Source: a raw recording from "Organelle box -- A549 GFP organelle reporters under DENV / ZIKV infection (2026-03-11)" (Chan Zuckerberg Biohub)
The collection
Live human A549 lung adenocarcinoma cells, each well carrying one GFP-tagged organelle marker, were filmed in 3D on a spinning-disk confocal every 6 h in two uninfected replicate wells, a dengue-infected well and a Zika-infected well. With this marker there are 17 uninfected, 9 dengue and 9 Zika fields. Fields of one well may overlap and are not independent replicates.

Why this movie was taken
It is one uninfected control field, well A5; nobody chose it for what it shows. Left panel: GFP-tagged EDC4, a marker for P-bodies, as a maximum projection that may not span the cells' whole depth, shown reduced in size with fixed contrast and gamma 0.7; the brightest parts can saturate. Right panel: label-free phase of the same field, one plane, reconstructed from brightfield. There are only 4 frames, at 0, 6, 12 and 18 h after the first; filming began a few hours after virus was added to the infected wells. 0.353 µm per pixel. Cells can move, divide or detach unseen between frames. Bleaching, drift and focus are not corrected.

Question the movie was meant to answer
Without virus, how do the EDC4 signal and the cells' number, shape and arrangement compare from frame to frame over 18 h, as a reference for the infected wells?

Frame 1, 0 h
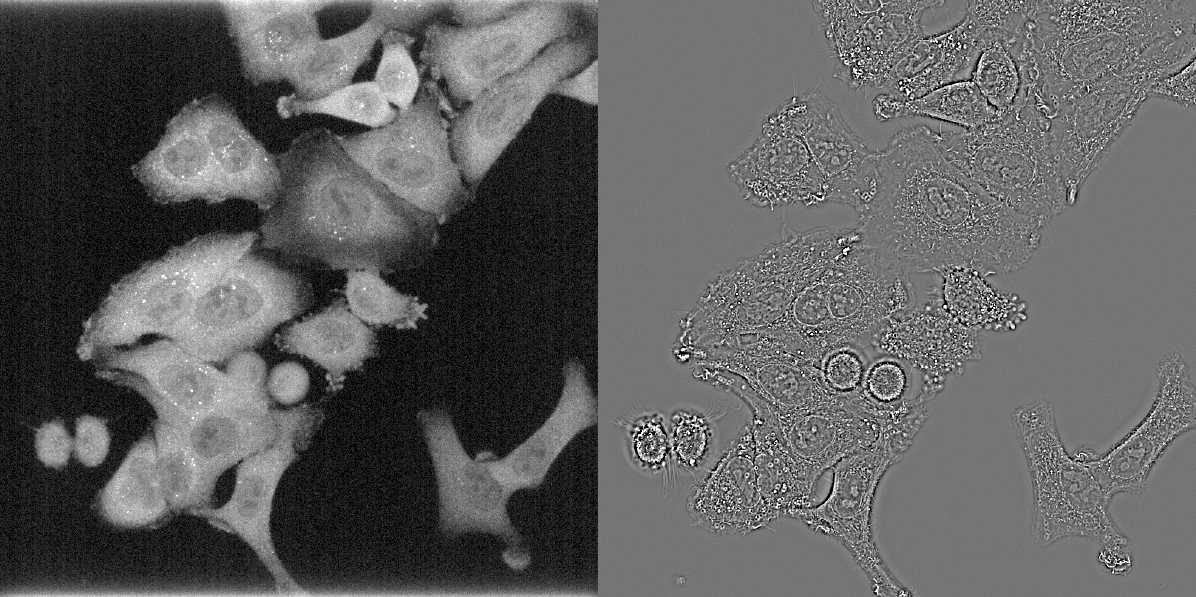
EDC4 is a scaffold of the mRNA decapping machinery: it joins the enzyme DCP2 to its activator DCP1, and these proteins concentrate with translationally silent mRNA in P-bodies. P-bodies are membraneless condensates that exchange molecules with the surrounding cytoplasm, so their number and size shift with mRNA supply, stress and cell cycle. In other work, flaviviruses have been reported to disperse P-bodies or recruit their proteins. This uninfected field shows how much A549 cells vary without virus.

Most EDC4 signal here is a diffuse cytoplasmic pool, with small puncta, probably P-bodies, scattered in many cells and often near the nucleus. Nuclei are somewhat dimmer, and the still darker patches within several are probably nucleoli. Puncta that appear over nuclei may lie above or below them, since this is a projection. Cells differ in both diffuse level and puncta number, perhaps through expression, thickness or cell-cycle stage.

The cells form loose epithelial islands with ample free substrate, and most are flat and well spread. Two pairs are rounded. The isolated pair, with fine fibres reaching the substrate, is probably two daughters finishing division; the pair on the lower island could also be dividing. Rounded cells show few distinct puncta, but their thickness could hide them.

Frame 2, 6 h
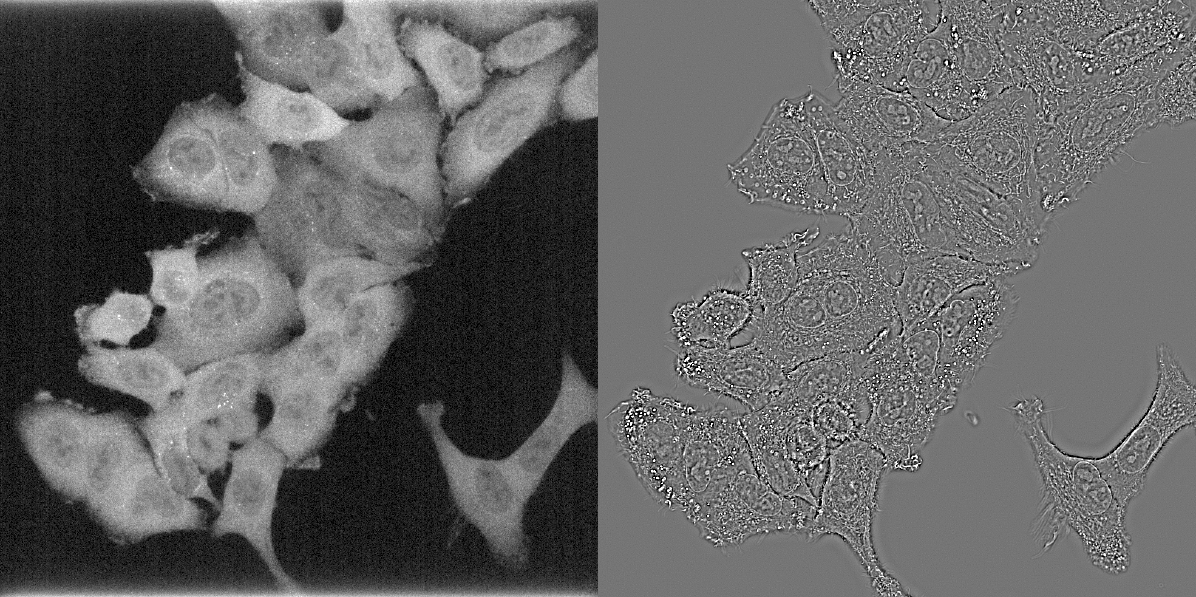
The island is filling in as cells divide, flatten and make new contacts. The isolated rounded pair is gone, and well-spread cells now occupy that spot and join the lower island, which supports the earlier reading of daughters finishing division. Flat cells also cover the place of the island's rounded pair, but a compact, still partly rounded pair now lies about 20 µm deeper in the lower island. It is either a newly divided pair or the earlier one displaced and slow to spread. Two compact, brighter cells lie where a large flat cell was, and two nuclei sit where the broad dim cell had one. Both suggest divisions between frames, although migration could also explain them. The islands now touch more broadly, and the separate cell pair has changed shape, leaving thin trailing fibres.

Distinct EDC4 puncta fall to roughly half their first number across the field, including in the persistent doublet and the large cell below it, while the diffuse pool stays strong. The compact pair in the lower island shows almost none. In human cells P-bodies disassemble around mitosis, and daughters begin with fewer than the mother had (PMC3534667), so division could account for part of the loss. Changed mRNA supply could also shrink them, and a slight focus shift could hide such small spots. A drop in puncta can therefore appear without virus.

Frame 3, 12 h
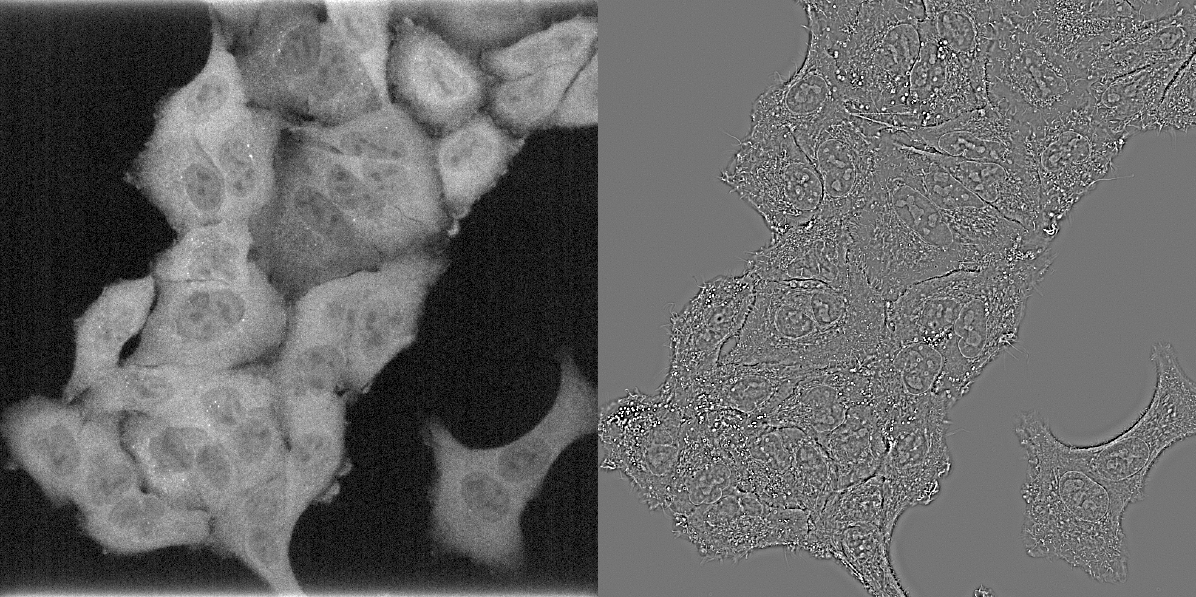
The cells are closing the island into a more continuous sheet by spreading and sealing gaps. The two compact, bright cells have flattened: one now lies along the upper edge of the large cell and bridges the notch to the doublet, and the other has stretched along its side, leaving a narrow opening. Their diffuse EDC4 signal now resembles their neighbours', so the earlier brightness probably reflected thickness more than extra protein. This fits daughters respreading after mitosis but does not prove it. The compact pair inside the lower island has likewise given way to flat cells with plain nuclei, and the tapering cell at that island's end now holds two nuclei where it had one, so it probably divided. The central group appears to hold an additional nucleus, from division or migration, yet only one nucleus now lies in clearly dim cytoplasm, so the supposed daughters of the dim cell no longer match in EDC4 level. The separate pair stays joined and has broadened.

EDC4 puncta decline again across the field, to less than half the 6 h number and close to what image noise alone would give, while the diffuse signal dims by only about 5%. A few survive: two are prominent in the doublet and several faint ones lie in the newly spread bridging cell. Such a small dimming is too little to explain the loss by bleaching alone. Nucleolar patches look clearer, which argues against gross defocus, although a slight blur or shift in the imaged depth could still hide puncta. Real shrinkage of P-bodies in this growing uninfected sheet remains possible.

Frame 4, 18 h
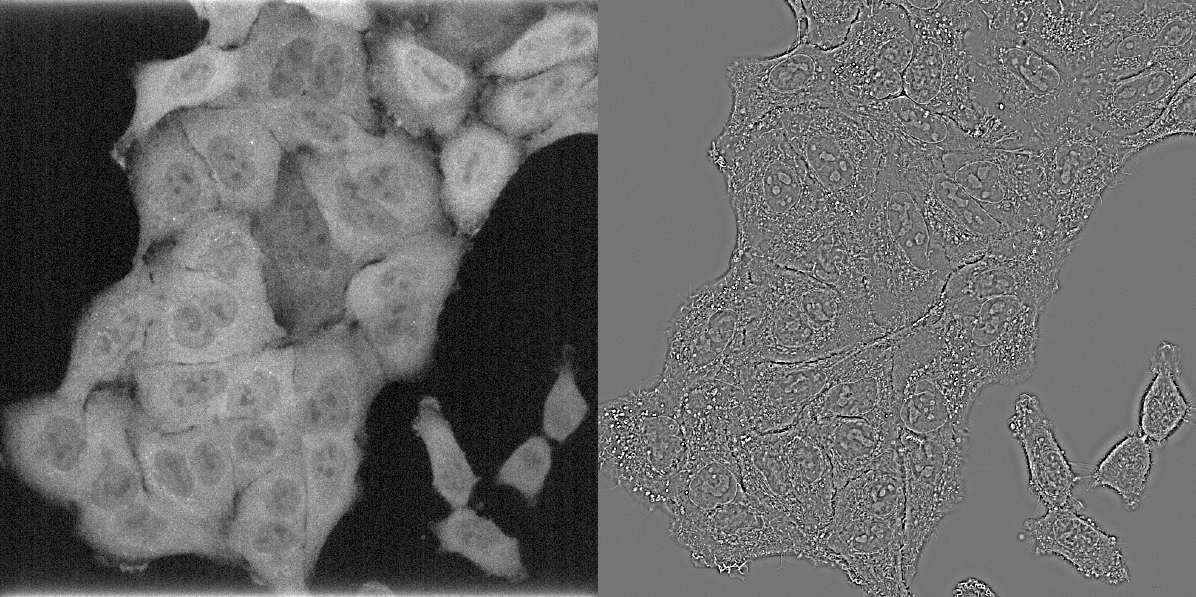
The separate pair has probably proliferated: four smaller cells, grouped as two touching pairs, now occupy the spot where two broad cells lay. Both parents dividing within these 6 h is the simplest explanation, and near-synchrony would fit sister cells, though no mitosis was caught and migration into view remains possible. Their narrow bodies and small contacts suggest daughters that have not fully respread.

The main island keeps closing. Cells beside the former slit on its outer side have largely sealed it, the doublet has spread and flattened, and flat cells have broadened the base of the lower island's tail, leaving a shorter taper toward the field edge. The dim cell now occupies a narrower strip as brighter neighbours fill space around it. Its EDC4 signal stays low, so a lasting expression difference is plausible, although thickness may contribute.

The doublet's two prominent puncta have given way to fainter ones, and the lower island shows fewer, while diffuse EDC4 remains strong. P-bodies may have shrunk or dispersed, but focus or bleaching could hide them, so punctum loss alone would be weak evidence of infection.

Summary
EDC4 supports mRNA decapping by linking DCP2 to DCP1, and exchanges between a soluble cytoplasmic pool and P-bodies. Throughout the movie most signal is diffuse, and small puncta, probably P-bodies, differ from cell to cell. At 0 h puncta are most conspicuous, the cells form loose islands, and two pairs are rounded, probably around division. By 6 h flat cells occupy both sites and the islands touch more broadly, but another compact pair, new or displaced, lies deeper in the lower island. That pair flattens by 12 h, as do two compact, bright cells that come to match their neighbours, so thickness probably explained much of their brightness. The tapering cell of the lower island gains a second nucleus by 12 h. Proliferation and spreading then close gaps, leaving a nearly continuous sheet at 18 h, when four small cells replace the separate pair. Distinct puncta decline across the whole field at each step, most strongly by 12 h, with only a few prominent ones surviving, while diffuse EDC4 remains strong. The uninfected population thus grows and reorganises while visible P-bodies decline; individual divisions are inferred, because 6 h intervals hide them.

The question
The movie answers this partly. Cell number and arrangement are the clearest part: by rough count, the mid-20s at 0 h become the upper 30s at 18 h, including cells cut by the field edge, cell cover rises from about 44% to 64% of the field, and loose islands merge into a sheet. The rounded pairs at 0 h are replaced by flat cells by 6 h, and the compact cells of 6 h flatten by 12 h. Diffuse EDC4 stays cytoplasmic in all four frames, varies between cells and dims by only about 10%. Detectable puncta fall from about 150 to 80, 35 and 20 at one fixed threshold, the last two close to the noise level. Three other uninfected fields, one from this well and two from the replicate well, decline in the same direction, so the trend is not peculiar to this field. Dimming alone is too small to explain it, but slight blur, incomplete depth and crowding cannot be separated from real P-body loss. Infected wells therefore need comparison with controls at the same time point, not with their own first frame.

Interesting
1. A large lower-island cell appears to keep two touching nuclei, or one deeply lobed nucleus, in all four frames. It could be a binucleate or polyploid cell dividing slowly. Confidence is moderate that the shape persists and low about ploidy. DNA and membrane staining with 3D imaging would test this.

2. The separate pair becomes two pairs between 12 and 18 h. If both cells divided, they may be sisters with similar cycle lengths. Confidence is moderate for division and low for kinship. Imaging every 10 minutes with a FUCCI cell-cycle reporter, across many pairs, would test whether sisters divide together more often than unrelated cells.

3. At 18 h a long, smooth boundary runs across several cells near where the upper and lower groups met. It could be a tensioned actomyosin seam, or simply overlapping cell edges. The line is clear, but tension is a guess. Staining actin, phospho-myosin and E-cadherin, then measuring recoil after laser cutting, would distinguish these.

